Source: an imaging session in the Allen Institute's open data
# VIP cells in visual cortex surge back quickly after fast gratings, but not after slow ones

In a mouse that is sitting still, a strong moving pattern quiets nearly every VIP interneuron recorded in the upper layers of primary visual cortex. Slow and fast patterns both do this. The larger difference between them appears in the second of grey screen that follows. After a fast pattern the cells surge back, and the surge grows with the drift rate of what has just vanished. After a slow one they give a brief blip and stay down for the rest of that second.

The 62 cells studied here also differ with depth. The blip is largest near the surface, and the response to the animal's own movement is largest lower down. All of this comes from one hour in one mouse.

## The circuit and the experiment

VIP cells are inhibitory neurons named for the vasoactive intestinal peptide they make. Other work has shown that they mainly inhibit somatostatin (SST) interneurons, which inhibit pyramidal cells and also inhibit VIP cells in return. Active VIP cells can therefore raise the gain of the cortex. Running activates them. Large, high-contrast gratings, which drive SST cells well, suppress them (Millman and colleagues, eLife, 2020).

The mouse was a male of five and a half months whose VIP cells made the calcium indicator GCaMP6f. Eight planes, from 51 to 289 µm deep and each about 400 µm across, were imaged about 11 times a second. The 62 cells are those with bright, clear signals, which favours active ones. Activity is given as ΔF/F, the percentage by which a cell's fluorescence exceeds its resting floor. That floor includes background signal, so the percentages understate the true changes. The focus drifted enough to change most cells' resting brightness more than 1.5-fold, and gratings seemed to nudge it too, shifting a single cell's reading by a point or two.

Although the session belongs to a project on learning, the mouse only watched. Striped gratings drifted in one of eight directions for two seconds, with one second of grey between them. One kind of block varied contrast from 5% to 80% at a drift rate of one cycle per second (1 Hz). The other held contrast at 80% and varied the drift rate from 1 to 15 Hz. Stripe width never changed, so a faster grating both moved and flickered faster. Each 14-minute block ran twice, with six minutes of grey at half time. A few of the 1,120 trials were blank.

This mouse hardly ran. Its wheel moved for 9% of the session, more often backward than forward. That left 877 trials in which it was still, and the visual results come from these unless stated otherwise.

## Contrast turns almost every cell down

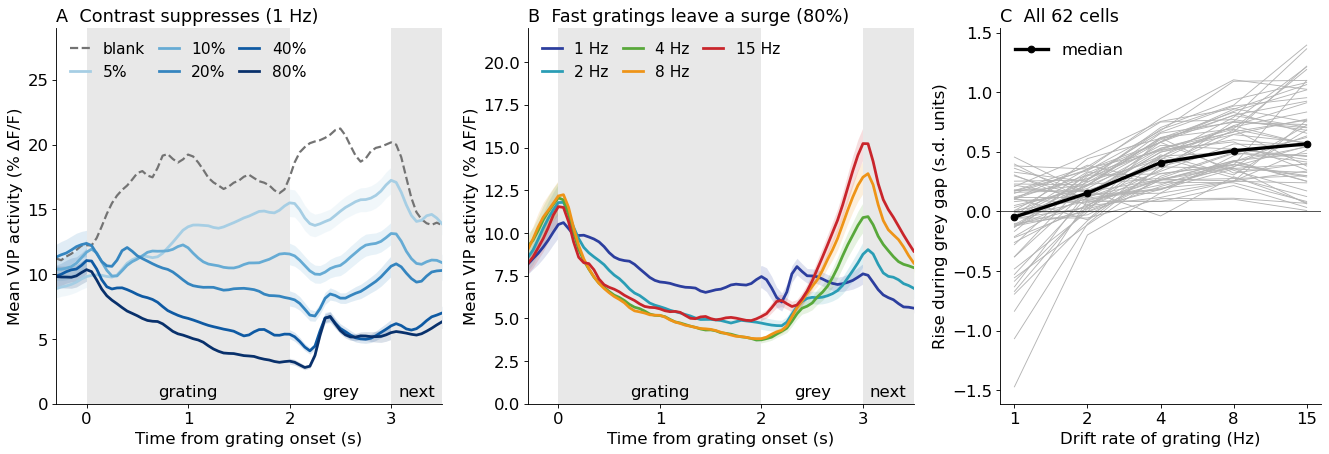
Activity fell steadily as contrast rose (panel A). In the last second of a trial the cells averaged 17% ΔF/F on the 12 blanks, then 14%, 11%, 9%, 6% and 4% at contrasts of 5, 10, 20, 40 and 80%. Half of the whole fall was reached at about 10% contrast. Of the 62 cells, 58 declined with contrast more than shuffled trials would allow, and none increased. After a strong, fast grating appeared, fluorescence began to fall within about 0.15 seconds.

This is the expected result, and inhibition from SST cells is its likely cause. A blank among gratings is not a neutral state, however. When the long grey period began, the population jumped to 35% ΔF/F, fell to about 14% after 20 seconds, and averaged 11% over the last five minutes. That happened only once, but it suggests that VIP cells overshoot when stimulation stops. Against settled grey, only contrasts of 20% and above held them down.

## Fast gratings leave a surge behind them

Gratings of 2 to 15 Hz all pushed the population to nearly the same floor, between 4.4% and 5.1% ΔF/F, while 1 Hz left it near 7%. Then the screen turned grey and the traces fanned out (panels B and C above). From the end of the grating to the end of the gap, activity rose by 0.1, 2.9, 5.6, 7.6 and 7.9 percentage points after gratings of 1, 2, 4, 8 and 15 Hz. The rise was still under way when the next grating cut it off.

The surge grew with drift rate in 50 of the 62 cells and shrank in one. Spiking inferred from the calcium signal told the same story. Late in the gap it was twice the settled grey level after 15 Hz, and little more than half that level after 1 Hz. On single trials, the cells' rises distinguished a preceding 1 Hz grating from an 8 or 15 Hz one with 83–86% accuracy, by a rule learned in the other half of the session.

The ordering appeared in both halves of the hour. Cells that were slipping into focus showed it as clearly as cells slipping out, and it was about ten times larger in cell bodies than in the surrounding tissue. Arousal or slow adaptation may set its size, since the surge was smaller in the calm opening minutes of each block, but it still depended on drift rate then. In the few trials when the mouse moved, the rises kept their order largely because fast gratings had pushed the cells lower. They then ended the gap about as high after 1 Hz as after 15 Hz (45% and 48%).

VIP cells are known to ramp up between familiar images in trained mice, and to keep ramping when an expected image is omitted (Garrett and colleagues, eLife, 2020). One reading of such ramps is anticipation. Here the next grating was equally predictable after every drift rate, yet the ramp ranged from absent to steep. Whatever part anticipation plays, the ramp depends strongly on the stimulus that has just ended.

Nor does the surge simply mirror how far activity had been pushed down. In the contrast blocks, a strong 1 Hz grating suppressed the cells as deeply as any fast one, and the rise that followed was only 2 points. Calcium cannot reveal how much inhibition a silent cell receives, so a rebound from stronger hidden inhibition remains possible. Another guess is that fast gratings tire the pathway that inhibits VIP cells, leaving them unopposed for a moment.

## Slow gratings end with a blip and a second of quiet

The end of a strong 1 Hz grating produced a different event, visible in the darkest traces of panel A. The cells stayed down for a fifth of a second, rose abruptly, peaked about 0.4 seconds after the grating vanished, and fell back. They then sat near 5% ΔF/F, half the settled grey level, until the next trial.

The blip was reliable in 42 of 62 cells and appeared in the population on 90% of trials at 80% contrast. It averaged 3.1 points at that contrast, 1.4 points at 40%, and was barely present at 20%. In the most responsive cell it reached 19 points. No cell's blip depended reliably on the direction in which the grating had moved.

The quiet did not last on the rare occasions when no grating came next. Between 1.5 and 3 seconds into the grey, the cells averaged 16% ΔF/F after four 1 Hz gratings of 40–80% contrast, against 21% after eleven faster ones. Both are above settled grey. Slow gratings may therefore only postpone the surge, although the late rise could also be a response to the missing grating.

A plausible but untested explanation begins in the eye. Slow stripes dwell on each patch of retina long enough to adapt it, so a switch to grey should leave a brief negative afterimage. The cortex would treat this as one more pattern and go on inhibiting its VIP cells until it faded. Fast stripes average out and should leave little trace. On this view the blip marks a short handover between the real grating and its afterimage, and the surge shows what VIP cells do when the screen is truly empty to them.

## Shallow cells give larger blips, deep cells follow movement more

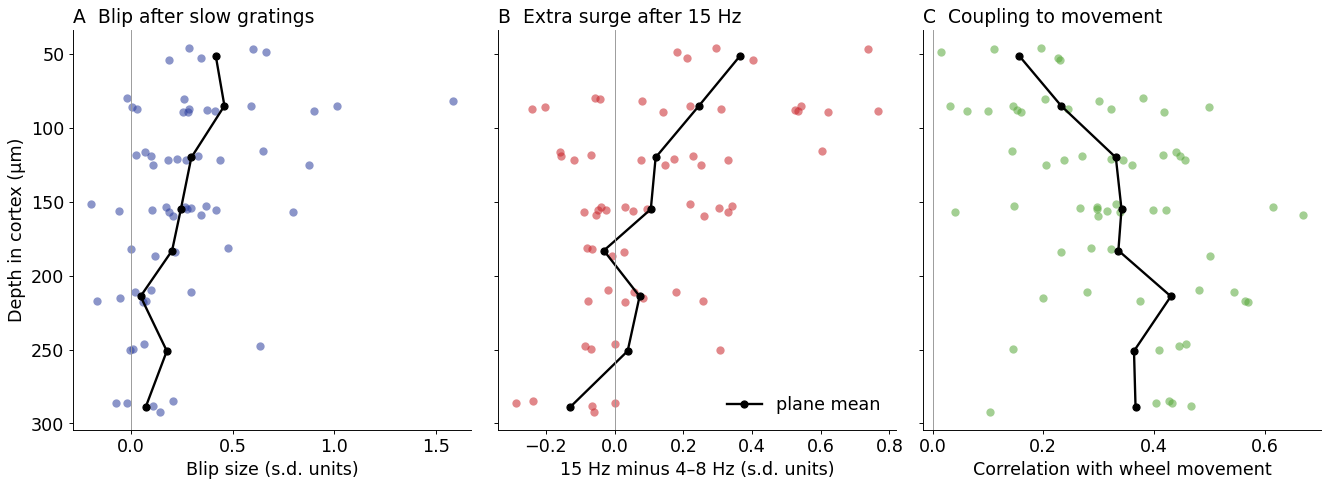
Each dot is a cell, with visual responses scaled to that cell's own trial-to-trial variability. Three properties changed with depth.

The blip was largest near the surface. It averaged 4.7 points in the 18 cells at 51–85 µm, 3.2 points in the 24 cells at 120–155 µm, and 1.6 points in the 20 cells at 183–289 µm. The rank correlation between scaled blip size and depth was −0.46.

The surge was present at every depth, and in ΔF/F it was at least as large in deep cells as in shallow ones, but its tuning shifted. In shallow cells it kept growing to the fastest rate, from 6.1 points after 8 Hz to 8.5 after 15 Hz. In deep cells it levelled off, with 11.0 points after 8 Hz and 9.0 after 15 Hz, a difference within trial-to-trial scatter. The extra surge after 15 Hz correlated with depth at −0.43.

Movement ran the other way. During the drift-rate blocks all three groups averaged about 7% ΔF/F while the mouse was still. When the wheel turned, the shallow group rose to 17%, the middle group to 28% and the deep group to 40%. Coupling to movement correlated with depth at +0.45.

All three gradients appeared in each half of the session and survived allowance for signal quality and changes in focus, although optical differences between planes cannot be wholly excluded. They are tendencies with wide overlap. Among the four shallowest planes alone, only the movement gradient remained significant. Even with depth allowed for, cells with a larger extra surge after 15 Hz were less tied to movement (correlation −0.39).

A changing mix of subtypes is one possible cause. In visual cortex, most VIP cells are more active during running, but a molecular type thought to lie in layer 1 does the opposite (Bugeon and colleagues, Nature, 2022). The shallow cells here showed a weaker rise with movement, not a reversal. In whisker cortex, a superficial, spiny kind of VIP cell rebounds more strongly from hyperpolarisation than its smooth neighbours (Georgiou and colleagues, Communications Biology, 2022). Either could contribute here, but these cells' molecular identities were not available.

## Movement frees the cells from slow gratings, much less from fast ones

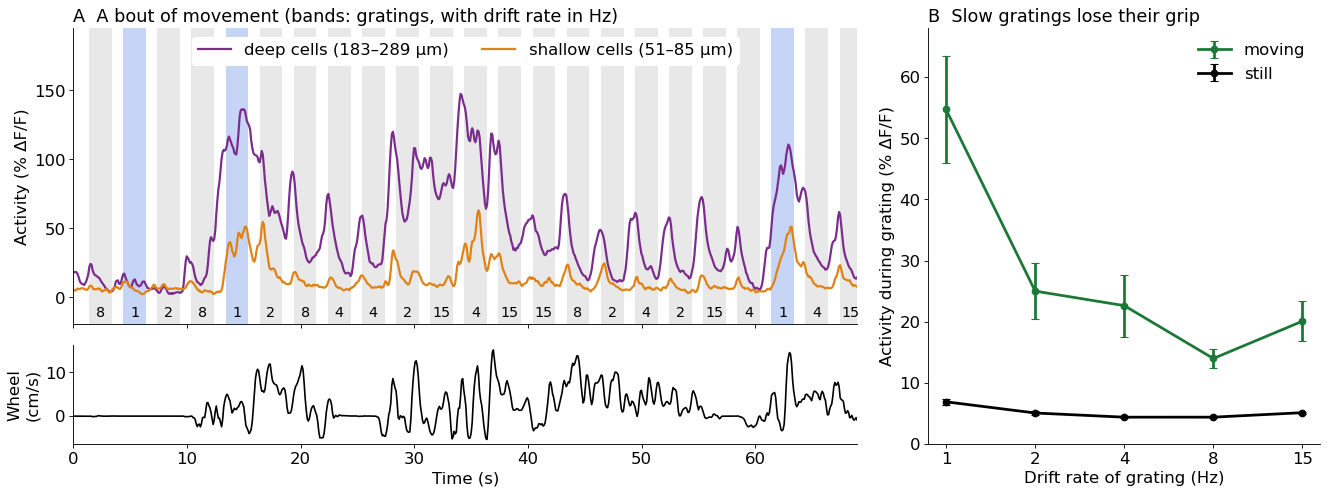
Movement was the strongest drive in the session. It raised 53 of the 62 cells and quadrupled mean activity in the drift-rate blocks, from 7% to 29% ΔF/F. The mouse did not need to travel forward. Pushing the wheel backward gave 24%, against 37% for forward movement. This fits a general signal of effort or arousal better than a signal of forward speed.

Fast gratings still cut into this activity, carving it into peaks in the grey gaps (panel A). Slow gratings often failed to. In the moving mouse, the cells averaged 55% ΔF/F during 1 Hz gratings and 19% during gratings of 4 to 15 Hz, all at the same high contrast (panel B). Wheel speed was similar, at 4 to 5 cm/s, and so was activity just before the grating. The difference was significant in 52 cells and appeared in both blocks. It rests, though, on only 10 slow trials against 63 fast ones, and its size is uncertain. The slow trials averaged 81% in the first block and 37% in the second, and five more in the contrast blocks averaged 36%.

A weaker version appeared in the still mouse. The same 80%, 1 Hz grating held the population at 4.0% and 3.9% in the two contrast blocks, but only at 6.6% and 7.2% in the two drift-rate blocks. It is tempting to credit adaptation to a run of strong stimuli. Against that, the rate of the preceding grating had no reliable effect. The escape was also nearly absent in the calm first five minutes of those blocks (4.6%) and emerged as the mouse grew restless. Slow adaptation and arousal cannot be separated here.

Mutual inhibition between VIP and SST cells offers a mechanism. If slow gratings drive the SST side less securely than fast ones, extra excitation from arousal could tip the contest to the VIP side for slow gratings first. That is a guess, since SST cells were not recorded. If it is right, how fast the scene changes would help decide whether movement can raise cortical gain.

## Cells keep their habits, and direction matters little

Responses kept their shape across the hour. Between first and second blocks, the median cell's contrast curve correlated at 0.89, and its curve of surge against drift rate at 0.86. These shapes were largely shared, since curves from two different cells correlated at 0.87 and 0.74. Individual character showed in the ranking of cells, which held at 0.81 for the blip, 0.76 for coupling to movement and 0.52 for the extra surge after 15 Hz.

Direction was a weaker trait. At 5–10% contrast, about 19 cells were tuned for it. The median cell's direction curve correlated at only 0.28 between blocks, or 0.47 among the tuned cells. Two random halves of the trials agreed about as poorly, so this reflects weak tuning measured on few trials and gives no sign that preferences changed.

Millman and colleagues found that VIP cells respond strongly to faint front-to-back motion, mainly during running. This still mouse showed at most a trace of that bias, assuming its screen was arranged as theirs was. Twelve of the 19 tuned cells preferred front-to-back motion or the oblique on one side of it, and almost none the oblique on the other. Chance would put about seven in those three directions, and because the cells fluctuate together the excess is marginal. The population as a whole had no significant preference. A faint grating in each cell's best direction, judged on separate trials, gave on average no more activity than a blank (15% against 17%). The strong response to faint motion probably needs the running that this animal rarely did.

## Four cells that stand apart

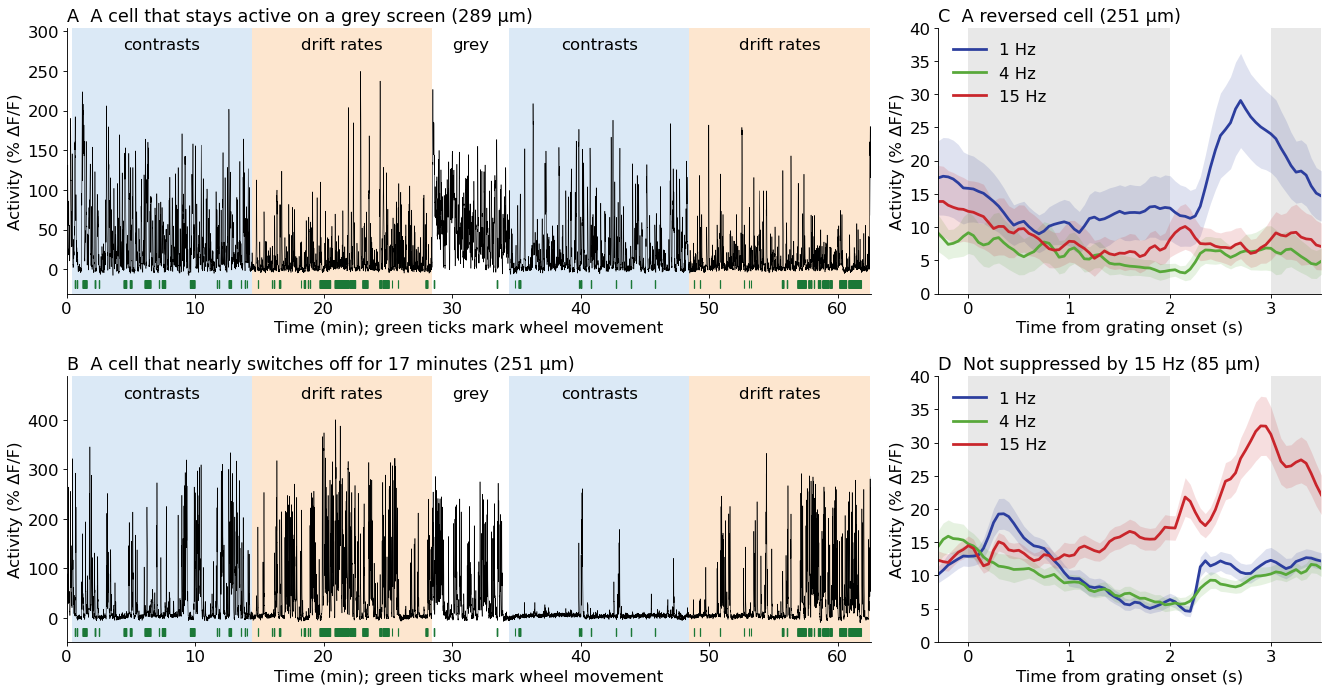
One cell at 289 µm behaved almost like a detector of emptiness (panel A). It stayed active throughout the long grey period, averaging 52% ΔF/F, about five times the population mean. It reached 76% on blanks, dropped to 28% at just 10% contrast, and to 2% at 80%. Unlike most deep cells it ignored the wheel (correlation 0.04). Nearly all the cells were suppressed by gratings, so it may be an extreme case of the common pattern and need not be a separate type.

A cell at 251 µm alternated between bouts of very large transients and near silence (panel B). For 17 minutes it exceeded 50% ΔF/F less than 2% of the time, against 29% in the rest of the session. Its resting brightness changed by only 6%, and its activity returned, so it had not left the focal plane. The silence covered the second contrast block, although it had been active for the same gratings in the first. The mouse was almost motionless then and other cells were also quieter, so this cell may exaggerate a slow fall in arousal.

Another cell at 251 µm was the only one to reverse the surge rule (panel C). It averaged 24% ΔF/F in the gap after 1 Hz gratings and 7% after 15 Hz, with the same ordering in both blocks. The high average came from large bursts on about a fifth of the slow trials. If slow gratings do leave an afterimage, this cell might be excited by it.

Finally, a cell at 85 µm escaped suppression by the fastest gratings (panel D). It held 15% ΔF/F during 15 Hz, twice its level at 4–8 Hz, in both blocks. It was also more active during faint gratings than during blanks, and had no relation to movement. It lies at the visual extreme of the shallow population.

## What this adds up to

In this mouse, VIP activity depended on the contrast now on the screen, the drift rate of the pattern just gone, and whether the animal was moving, in proportions that shifted with depth. If these cells disinhibit pyramidal neurons as they do in other studies, a stimulus arriving a second after fast motion meets a more receptive cortex in a still animal than one arriving after slow motion. That consequence was not measured. Eye position and pupil size were also unavailable, so the parts played by the eye and by quiet changes in arousal remain open.

